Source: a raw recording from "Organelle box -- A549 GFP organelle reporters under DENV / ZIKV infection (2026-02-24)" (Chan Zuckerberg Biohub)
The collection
Live A549 human lung adenocarcinoma cells, each well carrying one GFP-tagged organelle marker, were imaged in 3D every 6 h on a spinning-disk confocal, either uninfected or infected with Dengue or Zika virus. For this marker there are 17 uninfected fields (wells A3, B3), 9 Dengue fields (C3) and 9 Zika fields (D3).
This movie: one uninfected control field, well A3. Left, GFP-tagged VPS35, a marker for retromer / endosomes, as a maximum projection that may not span the cells' whole depth (gamma 0.7; the brightest parts can saturate). Right, one plane of label-free phase, reconstructed from brightfield. Predicted nucleus and membrane channels are not shown. There are only 4 frames, at 0, 6, 12 and 18 h after the first; filming began a few hours after virus was added to the infected wells. Scale 0.352 µm per pixel. Cells can move, divide or detach unseen between frames. Bleaching, drift and focus are uncorrected, and fields of one well may overlap. Nobody chose this field for what it shows.

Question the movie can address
Without virus, do the VPS35 signal and the cells' number, shape and position change over 18 h, as a baseline for the infected wells?

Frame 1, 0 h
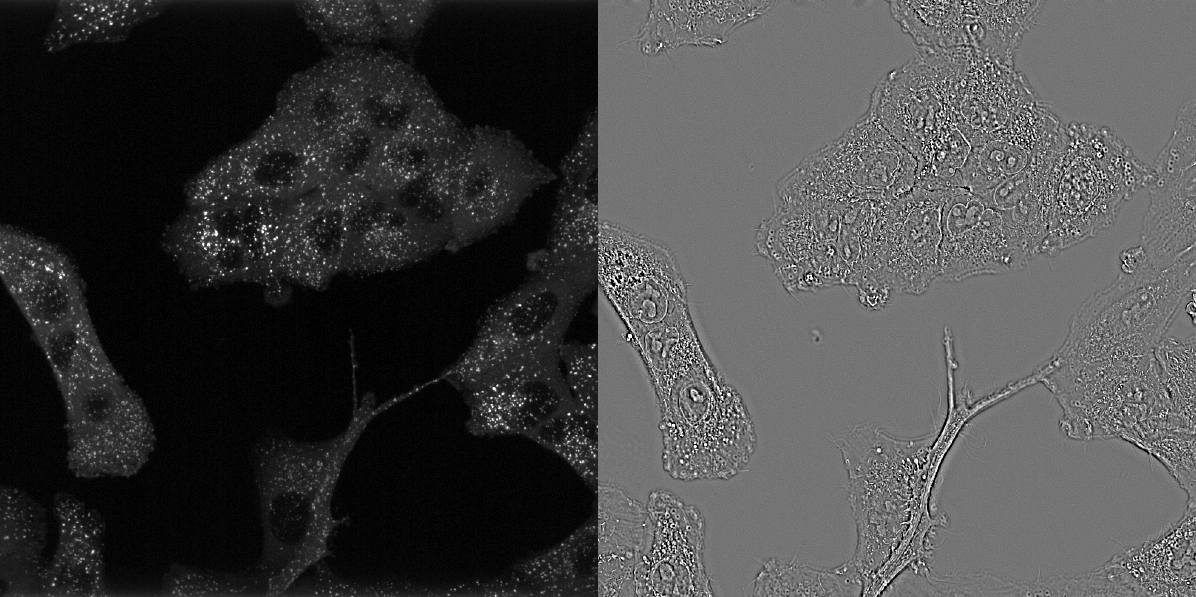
These A549 lung epithelial cells continually sort what they take up, and VPS35 is the core subunit of retromer, the complex that does part of that sorting. From other work, VPS35 joins VPS26 and VPS29, is recruited to endosomes by Rab7a and the sorting nexin SNX3, and helps return cargo to the Golgi or plasma membrane (PMC6031384) instead of letting lysosomes degrade it. The tagged protein fits that cycle here: bright puncta, probably retromer-coated endosomes, stand out from a dim cytosolic haze, while nuclei are dark. The few puncta over nuclei probably lie above or below them in the projection.

The culture is subconfluent, with cells covering a little over two fifths of the substrate: an island of about a dozen tightly joined cells and several smaller groups. Most cells look healthy, spread flat with distinct nucleoli in phase, and none is clearly rounded for mitosis, though one cell at the island's tip is packed with round vesicles. Puncta load already differs between neighbours: some cells hold dense, bright clusters beside the nucleus, others sparse, dim ones, perhaps reflecting expression or endosomal activity. A slender ridge of cytoplasm runs along a flat, nucleated cell and then forks, one branch reaching a neighbouring group and the other ending freely. It may be a separate spindly cell or the flat cell's own contracted edge. VPS35 puncta line the branch that reaches the group, so endosomes occupy even this narrow extension.

Without virus, the next 18 h will show how far growth, movement and ordinary endosome turnover alone change this pattern.

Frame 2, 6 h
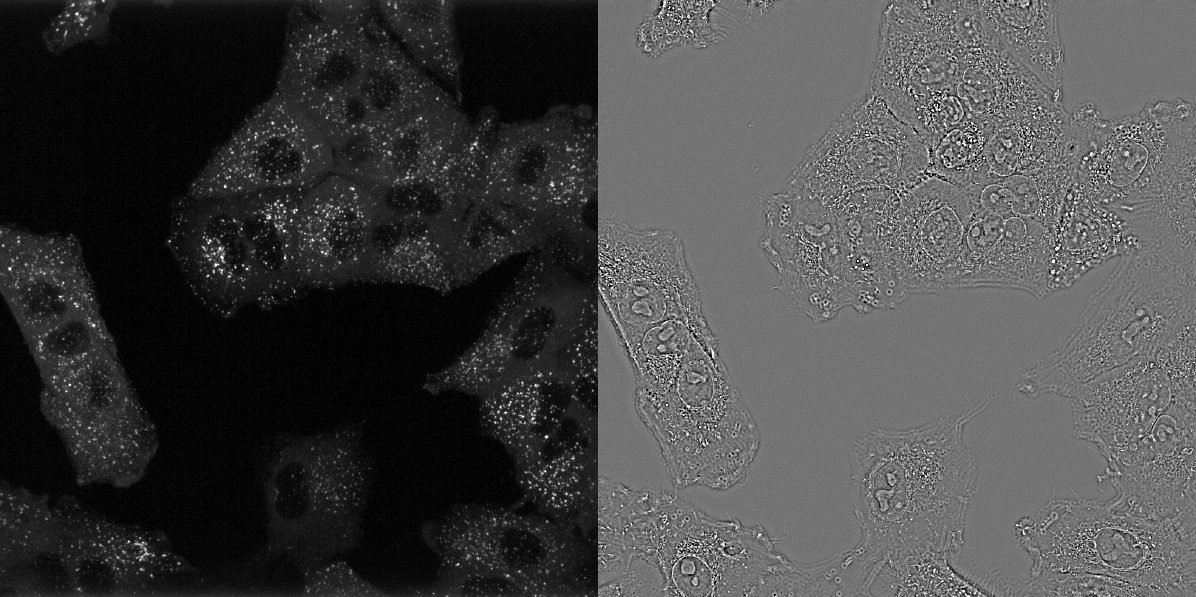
The cells keep remodelling their edges and contacts while endosomal sorting appears to stay steady. The long forked process is gone. The flat, nucleated cell it ran beside is still there, now broader and polygonal, with its VPS35 puncta gathered on the side of the nucleus where the process ran. A faint strand still points from that cell's corner along the old path, as a retraction fibre would, so the process probably detached and was withdrawn by actomyosin, either into this cell as it respread or into a separate slender cell that moved away. The neighbour it reached now has a short, blunt protrusion.

The island has joined the neighbouring group at its tip, and other cells have spread or moved in at the edges of the field, while the central gap stays open. At the joined tip, two cells packed with round vesicles stand where one did at 0 h. A division there is possible, but the second could have come from the neighbouring group, and no cell is caught in mitosis, so migration and division cannot be separated.

VPS35 remains punctate with dark nuclei, and densely loaded cells persist at the island's free end and in the group the process had reached. In both places two nuclei lie close together with their puncta on opposite, outer sides, a mirrored arrangement that sister cells or a binucleate cell could produce. Individual endosomes probably turned over many times in 6 h, so this persistence suggests that puncta load is partly a stable cell property, perhaps set by expression.

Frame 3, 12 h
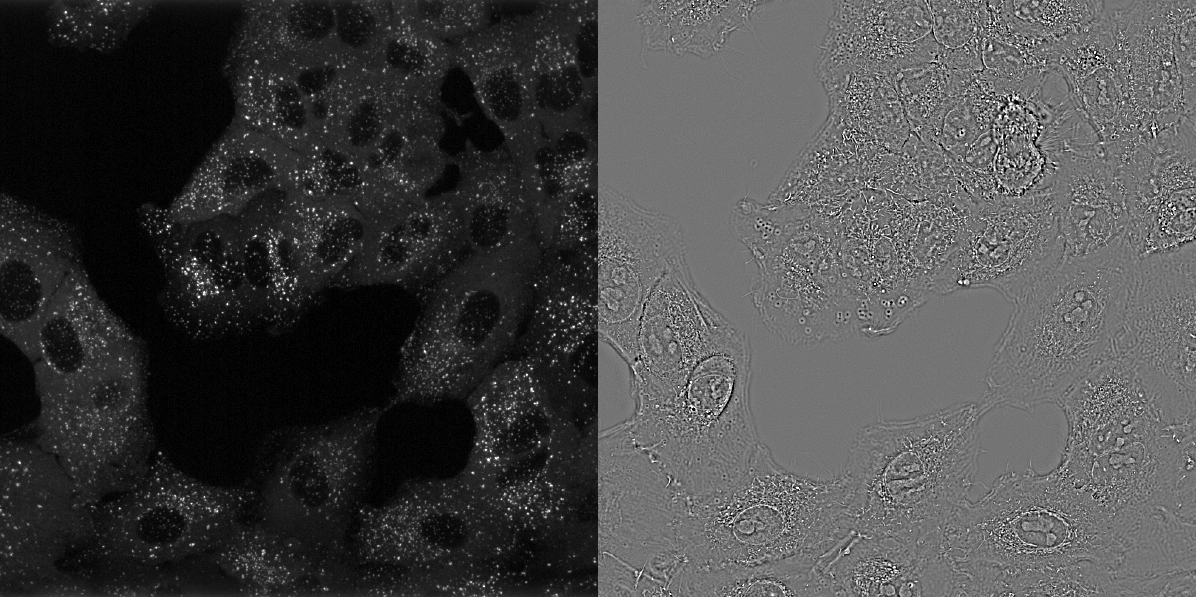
The culture is closing its open space as cells spread and form new contacts. The largest change is beside the island, where bare substrate beyond its far flank is now almost fully covered by flat cells. Many probably crawled or spread in from outside the field. The broad polygonal cell has met the densely loaded group, enclosing a small patch of bare substrate, and the cell between that group and the island now abuts the island. Cells cover about 70% of the field, up from about half, and more nuclei are in view, so proliferation or migration, or both, is filling it. The central gap has hardly narrowed.

Inside the island, two adjacent cells have rounded into rough, refractile bodies in phase. They are probably daughters finishing a division, since a side-by-side pair is expected then, but their coarse surface also fits dying cells. The gaps beside them are partly left over from substrate that was open at 6 h, but they also cut into ground that cells covered then. Thin strands radiate from the pair across them, so the rounding cells probably pulled away, leaving retraction fibres. Such fibres do not settle the cause, because cells detaching in interphase also form them (PMC10165398). VPS35 shows only diffuse haze and few puncta there, possibly because the cells rise above the projected depth.

Elsewhere, VPS35 stays punctate, and the two densely loaded sites keep their clusters on the outer sides of paired nuclei. This second interval strengthens the idea that puncta load is a lasting cell property, while endosome positions shift with cell shape.

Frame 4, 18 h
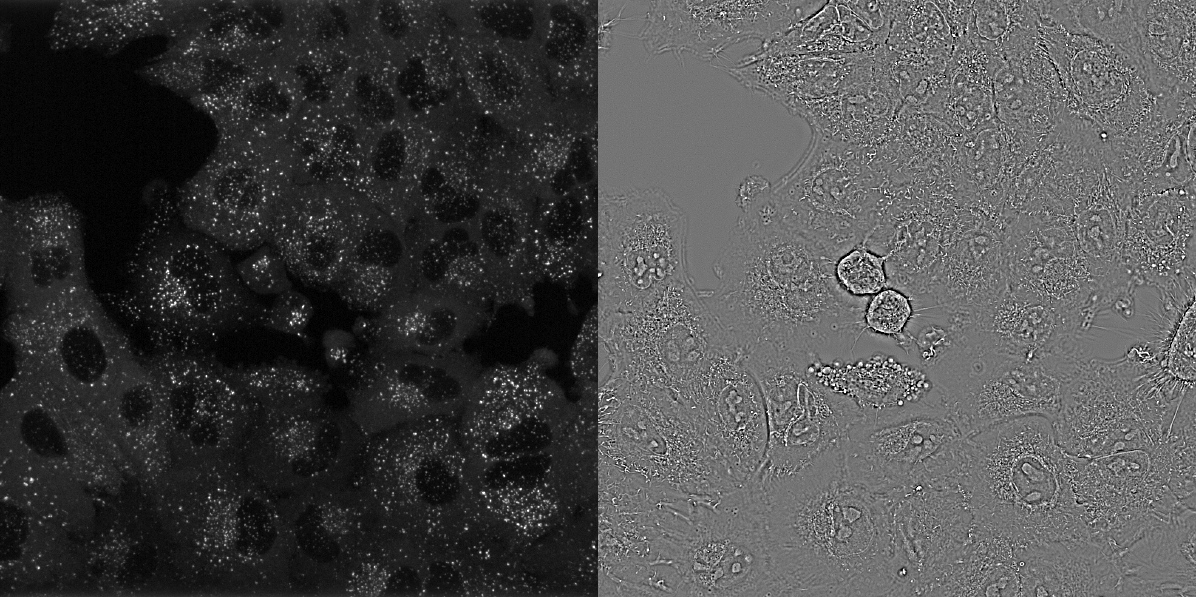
The cells have almost closed the central gap, leaving bare substrate mainly in one large area beside the island and in small clefts. Cells now cover about 85% of the field. Spreading from both sides and added cells probably both contribute.

Division now has better support. Two round, touching cells, each about 16 µm across, sit at the island's former edge, where one of its two densely loaded cells lay at 12 h. The other loaded cell is still flat beside them, so the pair is probably the progeny of its missing neighbour. Each has VPS35 puncta gathered largely into a compact cluster, as expected if sister cells inherited endosomes and are regrouping them after mitosis. The rough pair seen inside the island at 12 h is gone, and flat cells cover that site and its gaps. This favours daughters that respread over death, though neighbours could have replaced lost cells. Across another cleft, a refractile cell trailing radial fibres is probably rounding up.

Nearby, a coarse cell rimmed with round, knobbly bodies and some small rounded bodies may be blebbing or dying. The largest small body also holds a tight VPS35 cluster, so a compact cluster may follow from rounding itself and does not prove division. Uninfected wells are therefore not free of such shapes.

VPS35 stays punctate, often beside nuclei, with uneven load between cells. Puncta number per cell area is unchanged since 12 h and about an eighth lower than at 0 h. Over 18 h, the baseline is crowding and shape change without obvious loss of endosomal VPS35.

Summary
Retromer, built around VPS35, coats patches of endosomes and returns receptors and transporters to the Golgi or plasma membrane (known from other work). These A549 cells kept the pattern expected of it throughout: puncta in a cytosolic haze, with dark nuclei. At 0 h the cells formed an island and smaller groups on open substrate, and a forked process carrying VPS35 puncta ran beside a flat cell to a neighbouring group. By 6 h the process was gone and that flat cell had broadened. By 12 h cells had filled the substrate beyond the island's far flank, groups had met, and two island cells had rounded beside gaps crossed by thin strands. By 18 h the central gap had nearly closed, leaving one large bare area and small clefts. Flat cells replaced the rounded pair, and a new round, touching pair, where a densely loaded island cell had been, probably marks a recent division. A knobbly cell and small rounded bodies nearby may be dying. Retromer-marked endosomes moved with cell shape, while neighbours kept different puncta loads.

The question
The movie answers partly. Cells clearly change without virus: they cover about 43, 53, 71 and 85% of the field in successive frames, and visible nuclei go from roughly 24 to 46, an approximate count by eye. Three other uninfected fields fill in a similar way, from 43–55% to 83–94%. Division and immigration cannot be separated at 6 h spacing. Shape and position change too, through process loss by 6 h, rounding at 12 and 18 h, and spreading throughout. VPS35 localisation is stable, without general collapse into one cluster. Detected puncta fall from about 92 to 80 per 1000 µm² of cell area, mostly by 12 h. The contrast of a typical punctum drops about 5%, and the haze about 12%. The other three uninfected fields lose 5–12% of puncta per area, so a mild decline belongs to the baseline. Spreading, bleaching or focus could cause it. Knobbly, rounded cells also appear in other uninfected fields, so they are not by themselves a sign of infection. Four of 17 fields, from two wells, suggest the normal range but do not set it.

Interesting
1. At two sites, one at the island's free end and one in a neighbouring group, two close nuclei lie between VPS35 clusters on opposite outer sides. The arrangement is clear by 6 h and lasts to 12 h at the first site and 18 h at the second, where a curved line resembling a cell border separates the nuclei in phase at 18 h. These could be sister cells with mirrored endosomes, and the second site is less likely to be one binucleate cell. Confidence in the arrangement is moderate, in its cause low. The membrane channel and faster imaging through mitosis would decide.

2. Cells at the island's free edge hold round, clear bodies in phase from 0 to 12 h, near VPS35-rich cells, and vesicle-packed cells also sit at its opposite tip at 0 and 6 h. The bodies may be swollen endosomes, macropinosomes or lipid droplets. Confidence is low, because matching VPS35 rings are not resolved. Dextran uptake, a lipid dye and matched 3D planes would test this.

3. Cells differ in haze as well as puncta: at 18 h the flat, densely loaded cell beside the round pair has bright puncta but only about a third of its neighbour's haze. This low haze appears by 6 h, as the loaded cells spread and probably thin, so thickness may explain it. Alternatively, retromer recruitment to membranes may differ between cells, beyond total expression. Confidence is low. Segmenting puncta and cytosol in 3D, with endogenous VPS35 and Rab7 staining, would test it.

